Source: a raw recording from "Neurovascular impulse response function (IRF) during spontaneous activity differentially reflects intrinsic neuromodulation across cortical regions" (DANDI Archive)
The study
The authors use widefield imaging of dorsal cortex in awake, head-fixed mice to ask whether the coupling between spontaneous neuronal activity and haemodynamics depends on neuromodulation by norepinephrine or acetylcholine. Pupil, whisking and body movement track arousal.

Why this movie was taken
It is one of many resting-state recordings, not chosen for what it shows and possibly uneventful. Male Thy1-jRGECO1a mouse, window over one hemisphere, anterior up (picture may be rotated or mirrored); edges of an implanted electrode array may show. Left: population neuronal calcium (jRGECO1a, -11.4 to +11.2% dF/F). Middle: acetylcholine (GRAB-ACh, -20.8 to +27.5%). Right: total haemoglobin, i.e. blood volume (-2.0 to +4.1 µM). Same field in all; brighter is more, relative to each pixel's clip median, so constant signal is removed. No stimulus. 181 frames, 0-54 s, about 0.3 s apart; in the middle and right panels every other frame is interpolated. Pupil was 20-27% of eye diameter, widest at about 46-50 s; body movement was intermittent, largest at about 46-50 s. Fluorescence was corrected for haemoglobin absorption, but vessel artefacts can remain; motion and bleaching were not corrected. Smoothed; single cells not resolved; no spatial scale.

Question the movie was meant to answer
How do calcium, acetylcholine and blood volume vary across the cortex during spontaneous activity, and how do they relate to one another and to arousal?

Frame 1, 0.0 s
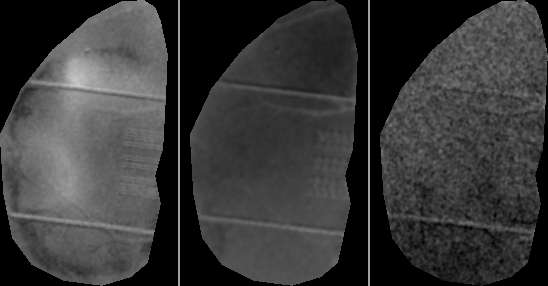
Neurons, cholinergic axons and blood vessels share this hemisphere of awake mouse cortex. jRGECO1a reports summed calcium in Thy1-expressing, mainly excitatory pyramidal neurons, including their dendrites and axons. GRAB-ACh reports extracellular acetylcholine, which in cortex comes largely from basal forebrain axons and typically rises with arousal and movement. Total haemoglobin rises when arterioles dilate; in other work this usually follows local activity by about a second or more, and neuromodulators can also act on vessels directly. With no stimulus, the experiment asks how closely the three track one another as arousal drifts.

At the start, pyramidal populations are active in patches: calcium is highest in a compact frontal-lateral area and in a broader band through central-lateral cortex, probably motor and somatosensory territory, while the lateral and posterior margins are lower. Acetylcholine is more uniform and below its clip median nearly everywhere, lowest in anterior, probably medial, cortex, which suggests weak cholinergic drive. Blood volume is near its median anteriorly and lower posteriorly, with no clear counterpart to the calcium patches. Either the vascular response lags or the coupling is loose; one frame cannot say. The straight paired lines and medial grid are implant or slight-displacement edges, not activity.

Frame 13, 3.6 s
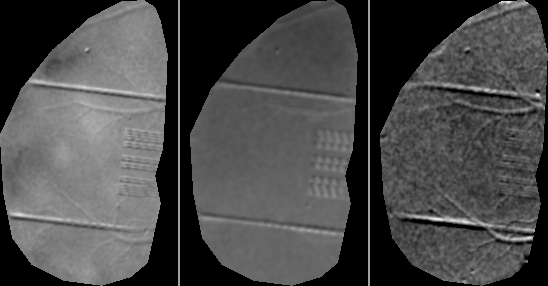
Pyramidal populations switch activity within fractions of a second, while cholinergic tone drifts more slowly and broadly. The frontal-lateral calcium patch gives way to a lateral one at 0.3 s, which is gone by 0.6 s; calcium then recovers widely, peaks posteriorly at 2.1 s, flares in frontal-medial and lateral cortex at 3.3 s, and by 3.6 s is more even, with small central foci. Such shifting patches fit spontaneous, locally synchronized cortical network activity.

Calcium falls about 10% in frontal and lateral cortex at 0.6 s, stays low until 1.5 s, and drops again frontally at 3.0 s. Vessel branches darken with the tissue around them while blood volume there barely changes, so a synchronized pause is plausible, although an optical error along vessels may shape its scalloped edge.

GRAB-ACh dips to about 1.2 s, then rises roughly 10% nearly everywhere while staying lowest anteriorly, suggesting a shared change in basal forebrain output. Blood volume rises at 2.4-3.0 s, most in posterior cortex and its branches, about a second after the posterior calcium peak, as delayed arteriolar dilation would. Rising acetylcholine could contribute. The response is back near the median by 3.6 s, and the paired vessel edges then reflect slight displacement rather than dilation.

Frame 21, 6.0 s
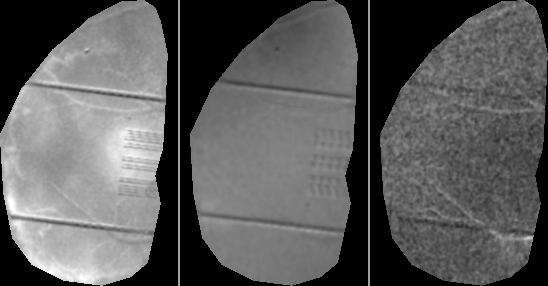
Pyramidal populations pass activity from one territory to another, then become active together over much of the hemisphere. Calcium leaves the central foci, rises laterally at 4.5 s and posterior-laterally at 5.1 s, then strengthens along the posterior margin, probably visual cortex, by 5.7 s. At 6.0 s a separate medial patch appears beside the implant within one frame, while central-lateral cortex stays lower. This could be a spreading cortical wave, but separately recruited areas linked by corticocortical or thalamic input fit the medial jump better. Branching, vessel-like detail in the lateral and posterior rise suggests some residual optical artefact.

Acetylcholine dips slightly around 4.5-4.8 s, mostly anteriorly, then climbs broadly by 6.0 s without copying the calcium patches, as expected if diffuse basal forebrain output sets it.

Blood volume sinks a little posteriorly and medially until about 4.8 s and regains its median by 6.0 s, when it is slightly higher laterally than medially. These changes, about half a micromolar to one micromolar, are only a few times the flicker between samples, so no local vascular response is clear. The medial patch is too recent to judge.

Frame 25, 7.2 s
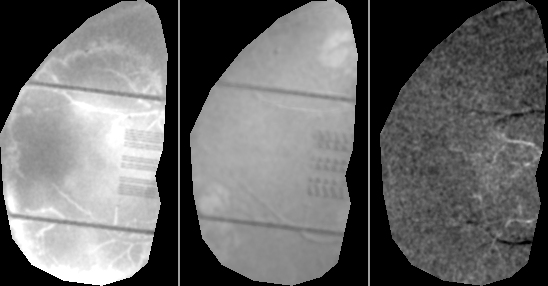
Medial and posterior pyramidal populations become more active together, and cholinergic drive rises across the hemisphere. The medial calcium patch enlarges by 6.3 s and eases briefly; by 7.2 s calcium is strong along the medial and posterior cortex, while central-lateral cortex, probably somatosensory, is lower. Vessel branches brighten along with the tissue between them, so an optical contribution leaves the exact size of the rise uncertain.

GRAB-ACh climbs nearly everywhere, including the formerly low anterior cortex. Two compact patches, frontal-medial and posterior-lateral, build from about 6.3-6.6 s, so my purely diffuse account was too simple. They may reflect local cholinergic release or uneven sensor signal. The frontal patch has no matching calcium peak, arguing against bleed-through from jRGECO1a.

Between 6.6 and 7.2 s, blood volume rises in fine medial branches and more faintly around them, roughly a second after medial calcium rose. Arteriolar dilation driven by that activity is plausible, although rising acetylcholine could contribute. The neighbouring dark vessel lines probably reflect displacement, so this remains provisional.

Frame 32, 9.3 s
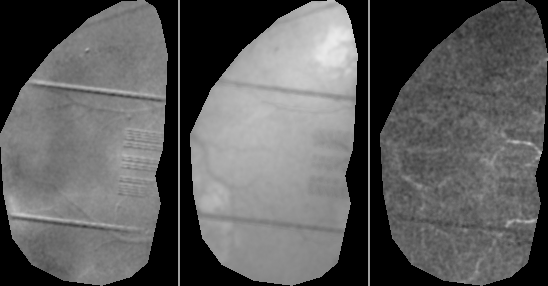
Pyramidal activity ends abruptly just after cholinergic tone passes its peak. Medial calcium eases by 7.8 s as a small central focus appears, surges again at 8.7 s, then falls widely by 9.0 and 9.3 s, from about 5% above the median to near it. This fits the end of a synchronized network active state. Tissue between vessels dims together with the vessels, so the fall is probably neuronal, though displacement visible at the implant edges adds sharp detail at 9.3 s.

GRAB-ACh rises to a maximum near 8.4 s, about 14% above its median over the field and 24% in the frontal-medial patch, and has begun to fall by 9.3 s. Basal forebrain release has probably started to wane, although tone is still high, as would be expected if arousal is receding from a small pupil maximum in these seconds.

Medial blood volume strengthens to about 7.8 s in the same branches, which remain bright after calcium falls, supporting arteriolar dilation that lags activity. Strong posterior activity draws a weaker response, so coupling is uneven. By 9.3 s lateral branches also gain blood; the same vessels darken in GRAB-ACh, probably from incompletely corrected absorption rather than local acetylcholine loss.

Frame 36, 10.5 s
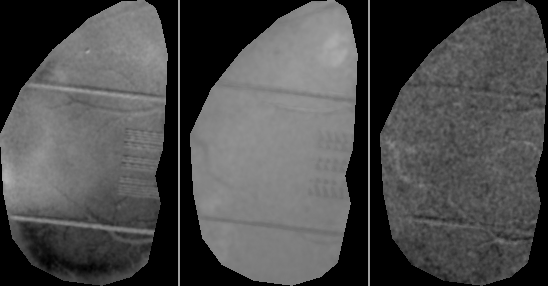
Posterior and lateral pyramidal populations diverge as cholinergic drive subsides. Calcium drops posterior-medially at 9.6 s, rebounds at 9.9 s only to about 1% above its median, and shows a central-lateral focus at 10.2 s, so the earlier active state is not restored. By 10.5 s activity is highest laterally while posterior cortex, probably visual, falls about 7% below its median. Local withdrawal of excitatory drive is plausible. The tissue dims between the dark vessels too, although optical error along those vessels may deepen the drop.

GRAB-ACh keeps falling, from about 10% to 5% above its median between 9.3 and 10.5 s, without copying the calcium pattern. Such a steady, shared decline fits waning basal forebrain release. The frontal-medial patch fades alongside its surroundings, so whatever makes it stronger scales with the shared signal.

Medial branches lose blood volume about a second after the medial calcium fall, consistent with arteriolar relaxation. Lateral branches peak around 9.6-10.2 s without a clear preceding local calcium rise, so acetylcholine or systemic input may contribute.

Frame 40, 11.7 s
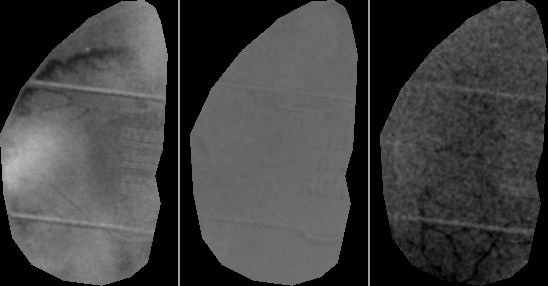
Posterior pyramidal populations recover while vessels there are still losing blood, so neuronal and vascular states briefly run in opposite directions. Posterior calcium stays low until 11.1 s, partly lifts at 11.4 s and is back by 11.7 s, when a lateral population, probably somatosensory, becomes strongly active after fluctuating for about a second. A new frontal-lateral drop follows vessel branches but includes tissue between them, so a local pause and an optical error could both contribute.

Blood volume falls in fine posterior branches from about 11.1 s and more diffusely through central cortex. A lag of roughly half a second after the posterior calcium fall fits arterioles relaxing back to tone, but the drop extends beyond that territory. Falling acetylcholine or a systemic change may therefore contribute. The lateral focus has no clear vascular response yet.

GRAB-ACh finishes its decline, nearing its median at 11.1 s and becoming almost uniform by 11.7 s, as waning basal forebrain release would predict. The mouse moves little during these seconds, so a brief quiet state may underlie the shared decline.

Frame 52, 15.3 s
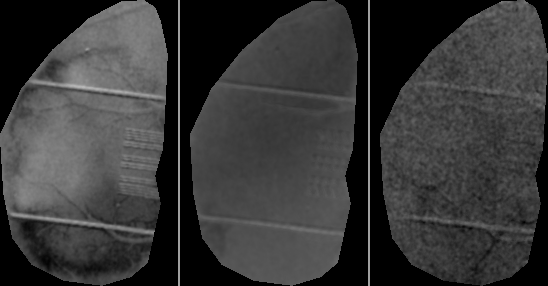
Frontal and lateral pyramidal populations fall silent or nearly so, then trade activity with posterior ones, while cholinergic drive holds near its median before declining. At 12.0 s the lateral calcium focus collapses and calcium drops about 10% over frontal-lateral and lateral cortex, the deepest change of the interval; a smaller posterior-lateral focus is left at 12.3 s, and frontal cortex rebounds at 12.6 s. Posterior cortex dips to 13.2 s, calcium recovers widely by 13.5 s, and lateral and posterior foci appear at 14.1 s. A central-lateral focus follows at 14.7 s before posterior calcium falls deeply again at 15.3 s. Recurrent local excitation and its withdrawal could explain this. Vessels outline the 12.0 s drop, so an optical error may sharpen it, but blood volume there barely differs from its neighbours.

Blood volume recovers centrally and posteriorly by 12.6 s, about a second after posterior calcium returned, while acetylcholine is flat; renewed arteriolar dilation needs no cholinergic rise here. The brief posterior dip is followed by only a weak loss, so coupling is uneven.

From about 14.1 s GRAB-ACh falls, most in anterior and medial cortex, probably as basal forebrain release wanes. The deep frontal drop came earlier, with acetylcholine near its median, so low cholinergic drive was not required for it.

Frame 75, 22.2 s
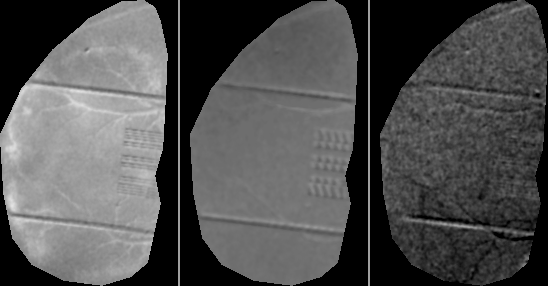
Cholinergic drive reaches a trough and recovers, and pyramidal activity is most uneven while it is low and the mouse is still. GRAB-ACh falls to about 11% below its median by 17-18 s, most deeply in anterior-medial cortex, steps up by 18.6 s and nears its median almost everywhere by 22.2 s, probably as basal forebrain release returns with renewed movement. Near the trough, calcium drops posteriorly at 15.3-15.6 s, by about 11% in frontal-lateral cortex at 16.5 s, and posteriorly again at 17.7 s. It then evens out, dips posterior-laterally at 21.0 s, and is broadly high by 22.2 s. In other work, quiet states with low acetylcholine permit larger, slow synchronized swings; that may apply here. The 16.5 s drop is bounded by vessel branches but fills the tissue between them and has no matching blood-volume change.

Blood volume stays slightly low through the trough, then rises broadly to a maximum at 19.2 s, about a second after posterior calcium recovered and acetylcholine stepped up. Delayed arteriolar dilation fits, though its breadth leaves room for a systemic or cholinergic contribution. It falls again by 20.4-22.2 s, especially posteriorly, while acetylcholine continues to recover, so acetylcholine alone does not set vascular tone.

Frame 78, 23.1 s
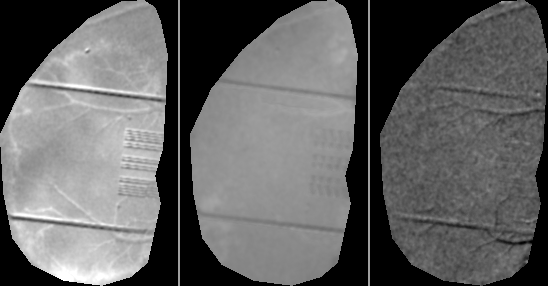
Posterior pyramidal populations activate strongly while cholinergic drive keeps climbing, much as they did around 6-7 s. Calcium jumps along the posterior margin, probably visual cortex, within one frame at 22.5 s; medial cortex follows by 22.8 s as central-lateral cortex, probably somatosensory, falls lower. By 23.1 s the medial rise has eased and posterior calcium remains highest. A travelling wave or separately recruited areas could both produce this order. The rise fills tissue between vessels, so it is probably neuronal, although brighter branches leave its exact size uncertain.

GRAB-ACh rises nearly everywhere, consistent with growing basal forebrain output. Faint frontal-medial and posterior-lateral patches reappear by 22.8-23.1 s, close to where they arose earlier. Their return favours a lasting local difference, such as innervation or sensor signal, over chance.

Posterior blood volume climbs by about 1 µM from its low at 22.2 s and is back at its median by 23.1 s, while anterior cortex gains much less. Beginning within a second of the calcium surge, this fits arterioles starting to dilate, although displacement edges hide whether the branches themselves have widened and interpolation blurs the onset.

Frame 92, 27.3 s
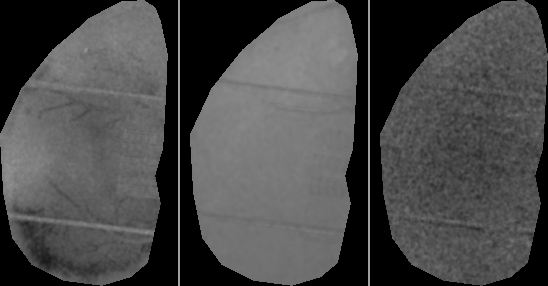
Cortex repeats the sequence of 6-10.5 s: pyramidal activation, a cholinergic peak, then posterior calcium loss as acetylcholine falls. Calcium forms a medial focus beside the implant and posterior-lateral foci at 23.7-24.6 s, while central-lateral cortex stays lower. It is widely high at 25.2-25.5 s, eases from 25.8 s and drops at 27.3 s, most deeply along the posterior-lateral margin. Withdrawal of shared excitatory drive is plausible; vessels darken too, but the tissue between them falls and the implant edges show little displacement.

GRAB-ACh peaks at 25.2 s, about 12% above its median, and subsides to near it by 27.3 s, probably as basal forebrain output wanes. The same frontal-medial and posterior-lateral patches swell and fade with it, supporting local differences that persist from one cycle to the next.

Blood volume is highest around 24.0 s in medial and posterior branches, roughly a second and a half after the calcium surge began, which strengthens the case for an arteriolar response. It persists medially at 24.6 s but is lower by 25.8 s while acetylcholine remains high, so cholinergic tone alone does not sustain the dilation.

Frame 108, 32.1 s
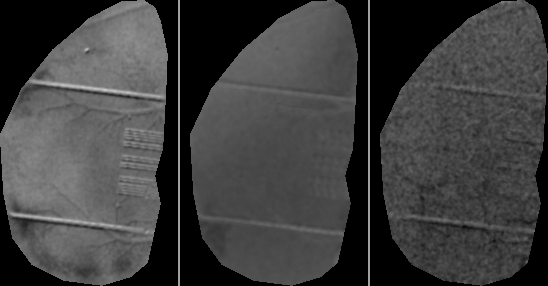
Posterior pyramidal populations complete another cycle of activation and withdrawal, and this time cholinergic drive rises only slightly with it. Posterior calcium falls to about 8% below its median at 27.6 s, recovers by 27.9 s, is strongest along the margin, probably visual cortex, at 29.4 s, then eases and drops sharply again at 31.8 s, leaving low patches by 32.1 s. A lateral focus at 29.7 s and a medial one at 30.6 s fit separately recruited areas better than one smooth wave. Frontal-lateral vessels switch from dark to bright between 28.8 and 29.7 s as calcium around them rises.

GRAB-ACh rises by about 5% between 28.2 and 29.4 s, hovers until about 30.6 s, then falls broadly by 32.1 s, probably as basal forebrain release wanes. A strong posterior surge therefore needs only a small cholinergic rise, far below those at 6-7 and 23 s.

Blood volume is low centrally and posteriorly at 28.2 s, about half a second after the posterior calcium loss. It then rises to a maximum near 30.0 s, about 0.6 s after the calcium peak and roughly three times as much posteriorly as anteriorly, consistent with delayed arteriolar responses; individual branches are not clearly resolved.

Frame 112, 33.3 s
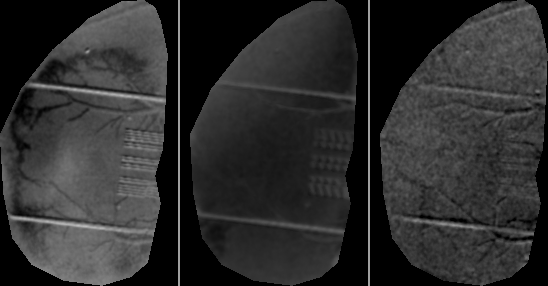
Cholinergic drive drops sharply while lateral pyramidal populations fluctuate in patches, the same pairing seen near the earlier trough, and again with the mouse nearly still. GRAB-ACh falls nearly everywhere, from about 6% to 13% below its median, most in anterior-medial and central cortex, probably because basal forebrain release is waning. Posterior-lateral calcium dips at 32.4-32.7 s and only partly returns by 33.3 s. A lateral focus at 32.4 s gives way to a more posterior one at 33.0 s and a central-lateral one at 33.3 s, probably in somatosensory cortex. These could be local active states, either travelling or separately recruited.

Frontal-lateral calcium drops from 32.4 s, deepest at 33.0 s. Similar drops accompanied low acetylcholine near 1 and 16.5 s, though the one at 12.0 s did not, so synchronized silencing during quiet rest is possible. The drop traces vessels along the lateral margin, but tissue between them falls as well and blood volume there does not change, so absorption error may exaggerate it rather than create it.

Blood volume edges down in medial and posterior cortex and holds steady anteriorly as acetylcholine and calcium fall. The change is barely above flicker, so it says little about which of the two the vessels follow. The sharp medial vessel lines largely reflect displacement.

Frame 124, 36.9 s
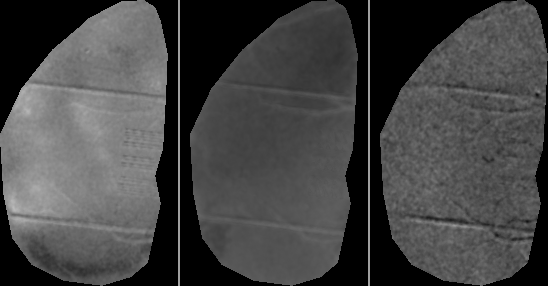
Cholinergic drive reaches its second deep trough and recovers, and the patchy pyramidal pattern largely gives way to broad activity as it does. GRAB-ACh is lowest at 34.8 s, about 18% below its median and nearly as low in every region, then climbs to about half that deficit or less by 36.9 s, probably as basal forebrain release returns. Around the trough, a lateral calcium focus enlarges at 33.9 s, lies more posteriorly at 34.5 s and is lateral again at 35.1 s, so recurrent local active states fit better than one travelling wave.

Frontal-lateral calcium is deeply low at 33.9 s and lowest at 34.8 s, lifts partly between, and recovers by 36.3 s. It stays low while the implant edges pass from one polarity to the other, so displacement explains it poorly; synchronized withdrawal of excitation is more likely than I allowed, although the vessel pattern keeps an absorption error possible. By 36.9 s the posterior margin, probably visual cortex, falls smoothly across tissue, a more convincing neuronal drop.

Blood volume recovers gradually from slightly low values to about its median, with a brief broad rise at 36.0 s. The local calcium foci draw no clear vascular response of their own.

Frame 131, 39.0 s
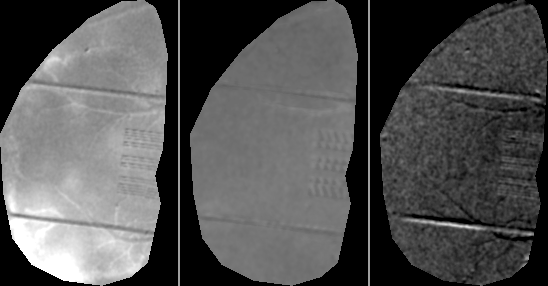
Cholinergic drive recovers toward its median while blood volume falls, and posterior pyramidal populations swing from low to very high activity. The posterior calcium drop reverses by 37.2 s, so it was brief, as a local synchronized pause would be. A compact lateral focus, probably in somatosensory cortex, appears at 37.8 s and fades over the next second. By 39.0 s calcium jumps within one frame along the posterior-lateral margin, probably visual cortex, with a small central focus. The surge fills tissue between vessels, supporting shared excitation, though brighter branches leave its exact size uncertain.

GRAB-ACh rises steadily and anterior-medial cortex catches up, leaving it nearly uniform by 38.7 s, probably through renewed basal forebrain release.

Blood volume declines broadly from 37.8 to 39.0 s, as it did near 22 s when acetylcholine also recovered. Because the fall extends far beyond the brief posterior pause, a shared vasoconstrictor influence, perhaps norepinephrine, or a systemic change is plausible; neither is measured here. The posterior surge is too recent to judge its vascular response.

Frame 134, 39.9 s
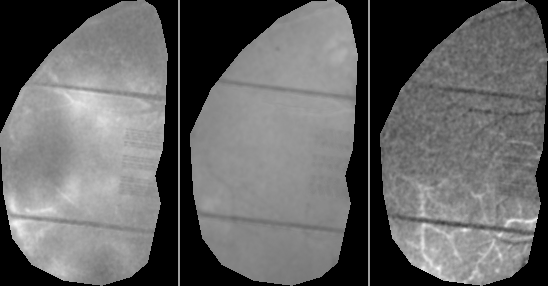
Posterior arterioles now dilate soon after the pyramidal populations around them became active, the clearest neurovascular response so far. Calcium stays very high along the posterior-lateral margin through 39.3 s and eases by 39.6 s, when activity strengthens in central-medial cortex, while central-lateral cortex, probably somatosensory, is lower. By 39.9 s a small posterior area has fallen too. The sequence fits either a travelling active state or separately recruited areas.

Blood volume rises in a branching posterior network by 39.6 s, and its branches stand out more by 39.9 s, some reaching medially. They brighten along their length as the paired implant edges weaken, so displacement explains them poorly. The lag is roughly half a second, though interpolation blurs the onset.

GRAB-ACh rises nearly everywhere, and the frontal-medial patch returns, suggesting growing basal forebrain output. Blood volume also rises elsewhere, but frontal cortex gains only about a third as much as posterior cortex. Local activity probably sets the posterior excess, while acetylcholine or a systemic change could add the shared part, which also ends the earlier broad decline.

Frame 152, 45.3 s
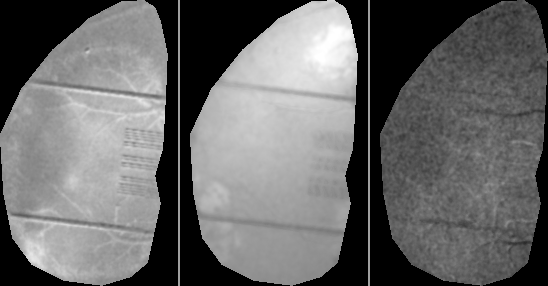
Cholinergic drive climbs and stays high while the posterior vascular response ends, so acetylcholine and blood volume part. GRAB-ACh steps up to about 12% above its median by 40.8 s, stays there, then rises to 13% by 45.3 s, most in anterior cortex and the frontal-medial patch, matching its high near 8.4 s. Sustained basal forebrain release is likely. Pupil and movement are already increasing during these seconds, before their largest values at about 46-50 s, so acetylcholine rises with mounting arousal rather than after it.

Posterior pyramidal populations surge again at 40.8 s, ease by 42.6 s, then reactivate posterior-laterally with a central focus at 44.4 s. Central-lateral cortex, probably somatosensory, stays mostly lower. Vessels sharpen as calcium rises, so some of this detail is optical.

Posterior blood volume peaks at 40.2 s and fades by 41.4 s, and the 40.8 s calcium surge draws no comparable new response, perhaps because the vessels were still relaxing. Blood volume then stays near its median, slightly low in frontal-medial cortex, with small posterior rises near 43.8 and 45.0 s and a central-medial lift by 45.3 s. High acetylcholine alone therefore does not keep arterioles dilated, which weakens my suggestion that it assisted the dilation.

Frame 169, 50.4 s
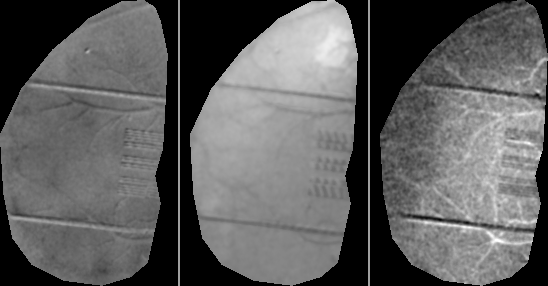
The largest arousal bout brings the strongest vascular response so far: arterioles dilate across most of the hemisphere, then relax. Pyramidal calcium is already broadly high at 46.2 s, and a strong central focus, probably somatosensory, forms by 47.1 s while lateral cortex is low. Blood volume appears first in discrete branches at 47.1-47.4 s, floods branches and intervening tissue by 48.0-48.6 s, reaching about 4 µM centrally, and by 50.4 s persists mainly medially. The roughly one-second lag fits neurovascular coupling, but the response extends into low-calcium lateral cortex, so conducted dilation or a systemic, movement-linked change probably adds to it. By 50.4 s the early branches fade while the diagonal vessels, dark at 47.1 s, remain bright, possibly venous drainage, though displacement contributes.

Posterior calcium dips at 48.0 s, rebounds, then calcium falls widely by 50.4 s.

GRAB-ACh reaches its highest level at 46.2-47.4 s, steps down as blood floods in and vessels darken, holds about 12% above its median until 49.8 s, then falls. The step coincides with added absorption and may be partly optical; the later fall continues as blood leaves, so release probably wanes only as the movement ends.

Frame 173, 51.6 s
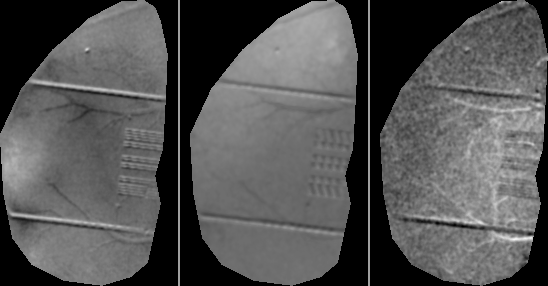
Cholinergic drive withdraws quickly after the arousal bout, and a lateral pyramidal population becomes strongly active on its own. GRAB-ACh falls everywhere, most steeply in anterior cortex between 51.0 and 51.6 s, when it halves there. The frontal-medial patch nearly disappears with it, probably because basal forebrain release drops as movement stops.

Calcium shows a weak medial rise and central-lateral dip at 50.7 s, then low posterior patches at 51.0-51.3 s. By 51.6 s a lateral focus, faint one frame earlier, grows strong while central cortex stays low and posterior cortex recovers. It fills tissue smoothly, so recurrent local excitation, probably in lateral sensory cortex, explains it better than the displacement that sharpens the implant edges. Lateral foci also appeared during cholinergic declines near 11.7 and 33 s, so the pairing recurs, without proving cause.

Medial blood volume subsides slowly as arterioles and veins empty and regain tone, while lateral blood volume stays close to its median, fluctuating no more than it does between samples. The lateral focus has therefore drawn no vascular response yet.

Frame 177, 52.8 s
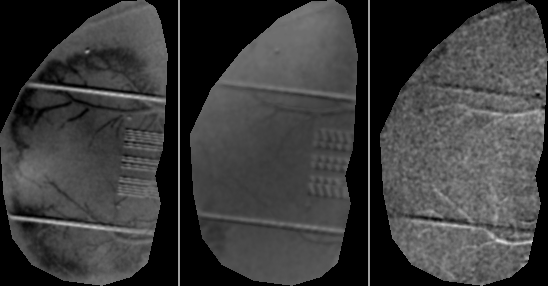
Cholinergic drive keeps withdrawing, and lateral pyramidal populations switch on and off instead of staying active. GRAB-ACh falls everywhere and is lowest in central cortex by 52.8 s, with the frontal-medial signal losing most, probably as basal forebrain release wanes after the arousal bout. The lateral calcium focus eases by 51.9 s, returns slightly nearer central cortex at 52.2 s, collapses by 52.5 s and is faint by 52.8 s. Alternating recurrent excitation and pauses could explain this, though sampling is too coarse to establish a rhythm. Posterior calcium also dips in patches.

A frontal-lateral calcium drop, faint at 52.2 s, becomes deep by 52.8 s, again while acetylcholine falls and the mouse is still. Synchronized silencing is possible: the tissue between vessels falls by about 7%, and earlier drops were as deep with the implant edges in either polarity, so displacement is a poor explanation. The scalloped outline and strongly darkened vessels still allow an absorption error, because a change in oxygenation could alter absorption while total blood volume stays steady.

Medial blood volume subsides toward the lateral level, consistent with arterioles regaining tone, and the lateral focus draws no clear vascular response.

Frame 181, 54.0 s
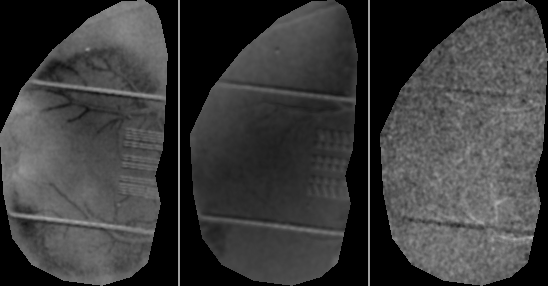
Cholinergic drive falls toward another trough while lateral and frontal-lateral pyramidal populations switch in opposite directions, as they did when acetylcholine was low before. GRAB-ACh drops steadily, most in anterior-medial and central cortex, while frontal-lateral cortex stays higher; waning basal forebrain release in a mouse that has stopped moving is likely.

A small lateral calcium focus at 53.1 s weakens by 53.7 s, as the posterior margin dips. By 54.0 s a broader lateral strip, probably somatosensory, becomes active within one frame relative to its low surroundings, and posterior calcium recovers. Local recurrent excitation and brief pauses fit this alternation.

Frontal-lateral calcium partly lifts by 53.7 s, then falls again laterally at 54.0 s while implant edges keep their polarity, which is opposite to that at 52.8 s during the previous drop. Displacement therefore does not explain these drops and synchronized silencing remains plausible, although vessel branching keeps absorption error possible.

Blood volume stays slightly above its median, with vessel detail flickering with displacement. Arterioles thus show no clear local response, though the last lateral surge is too recent to judge.

